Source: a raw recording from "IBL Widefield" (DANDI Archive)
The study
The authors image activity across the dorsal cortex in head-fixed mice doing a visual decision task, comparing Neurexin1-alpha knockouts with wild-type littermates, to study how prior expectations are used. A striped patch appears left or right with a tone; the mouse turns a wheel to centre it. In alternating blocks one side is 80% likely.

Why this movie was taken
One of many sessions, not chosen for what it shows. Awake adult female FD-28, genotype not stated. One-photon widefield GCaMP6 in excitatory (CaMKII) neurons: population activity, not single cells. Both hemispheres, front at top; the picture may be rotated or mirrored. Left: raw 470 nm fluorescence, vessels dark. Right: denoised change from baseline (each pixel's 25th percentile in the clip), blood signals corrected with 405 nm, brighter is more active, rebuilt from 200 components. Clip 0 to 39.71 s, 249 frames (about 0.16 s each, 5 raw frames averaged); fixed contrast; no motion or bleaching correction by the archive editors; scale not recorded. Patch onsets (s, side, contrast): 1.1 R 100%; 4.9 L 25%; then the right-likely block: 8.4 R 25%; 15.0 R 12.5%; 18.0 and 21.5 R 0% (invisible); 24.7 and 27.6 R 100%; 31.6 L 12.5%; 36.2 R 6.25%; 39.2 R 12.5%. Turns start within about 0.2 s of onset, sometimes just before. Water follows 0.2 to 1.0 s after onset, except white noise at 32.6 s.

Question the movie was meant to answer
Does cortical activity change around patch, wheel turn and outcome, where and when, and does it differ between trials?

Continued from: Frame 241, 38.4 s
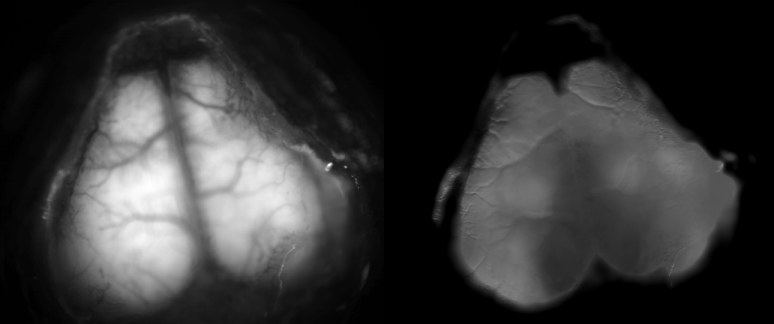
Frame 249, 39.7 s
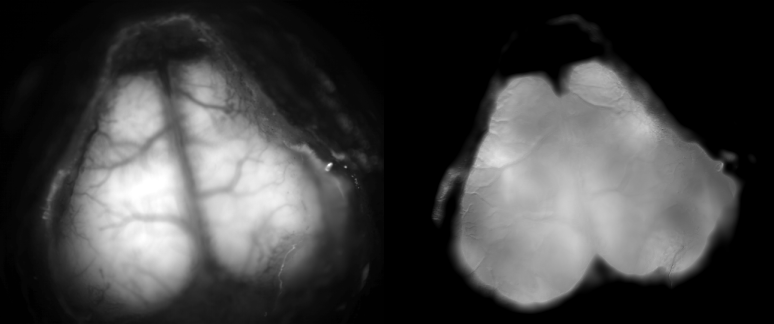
Excitatory neurons leave the retrosplenial quiet, dim more evenly, then fire across both hemispheres around the final faint patch. By 38.6 s the dip has largely refilled and one hemisphere's probable limb or trunk somatosensory focus is brighter; it fades by 38.9 s as the cortex dims.

Visual cortex in both hemispheres then climbs before the patch and is the brightest part of the cortex at 39.2 s, around onset, as it was before 8.4 s. At 39.1 s paired medial cortex farther forward, probably medial motor, begins to brighten too, and by 39.2 s activity extends back along the midline, while frontolateral cortex stays low. A rise this early cannot be a patch response; turn preparation, anticipation or arousal could drive it.

By 39.5 s retrosplenial cortex leads a steep, broad rise with little vessel relief, so displacement is an unlikely cause. At 39.7 s paired anterolateral foci flare, probably with mouth, whisker or paw action, while part of one hemisphere's posterolateral cortex stays lower. The same order followed full-contrast and invisible patches, again favouring shared action and arousal signals; these few trials cannot isolate contrast or expectation.

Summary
Excitatory neurons across the mouse's dorsal cortex fire in broad, mostly bilateral bursts separated by regionally distinct quiet. GCaMP6 reports their pooled calcium; in other mice steering a wheel, sensory signals are local to visual and frontal areas while movement signals cover the dorsal cortex (PMC8324299).

Around all eleven trials, activity rises within about 0.5 s of onset. Retrosplenial cortex rises before frontolateral cortex each time (clearly at 5.1, 21.6, 25.0, 39.5 s); frontolateral cortex then usually dominates (5.9, 22.1, 25.3 s), probably through wheel turning, licking or facial movement. Visual cortex tends to fall quiet about 1.3 to 2 s after onset (6.7, 16.7, 26.1 s), while a probable limb or trunk somatosensory focus may persist or flare. Just before patches frontolateral cortex is usually quiet and visual cortex relatively bright (8.3, 27.5, 39.2 s), but retrosplenial cortex may be low, rising or in a dip (36.0 s). Mice must hold the wheel still before a patch (PMC8137147), which fits the frontolateral quiet.

After the error, frontolateral activity strengthens at 32.8 s, somatosensory foci follow at 33.3 to 33.6 s, then sensorimotor quiet by 34.4 to 34.9 s. Deep retrosplenial dips follow many trials (10.1, 16.2, 22.9, 28.8 s), but are about as common between them (12.5, 30.1, 38.4 s).

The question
The movie answers this partly. Activity clearly changes around trials: broadly and midline-first, then frontolaterally, then as visual quiet. Patch, turn and reward are too close together to separate fully, and invisible (18.0, 21.5 s) and full-contrast trials share most stages, so action, tone or arousal probably dominates. One difference fits the patch: around all three full-contrast right patches (1.1, 24.7, 27.6 s) the visual pole of one hemisphere, opposite the patch if the picture is not mirrored, rises more than its partner; in the other eight trials it rises less or about equally. The error lacks an early deep retrosplenial dip, but so does the rewarded trial at 36.2 s, so this is not an outcome effect. Expectation and outcome effects remain unresolved: the one error is also the right block's only left trial. One animal cannot test genotype.

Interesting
1. Retrosplenial and medial visual cortex swing between burst and quiet within 0.2 to 0.6 s, on both sides at once, with or without a trial (20.0 to 20.3, 28.0 to 28.3, 38.1 to 38.4 s), irregularly about every 0.5 to 1.3 s. Bilateral fluctuations strongest near the midline are known from other mice (PMC6510533). I am sure the swings occur; the tiny brain displacement cannot make them, though blood signals may alter their depth. Full-rate imaging with electrodes, pupil and face video would test the cause.

2. A compact, probably limb or trunk somatosensory focus is repeatedly stronger in one hemisphere after both left and right patches (5.9, 16.2, 26.4, 33.3 s), and flares between trials (29.3 s). It could reflect preferred paw use or posture. The recurrence is fairly secure; the cause is a guess. Paw tracking, touch mapping and atlas alignment would test it.

3. Paired sensorimotor areas fall quiet while retrosplenial cortex is spared or active (3.8, 17.3, 24.0, 27.2, 34.6 s). This may mark stillness or an internal shift. I am fairly sure of the pattern; many sessions aligned to movement, with silencing of either region, could test coupling.

4. The one-sided visual signal to full-contrast patches is small and rests on three trials, so I am only moderately sure. More trials, left full-contrast patches and passive viewing would test it.

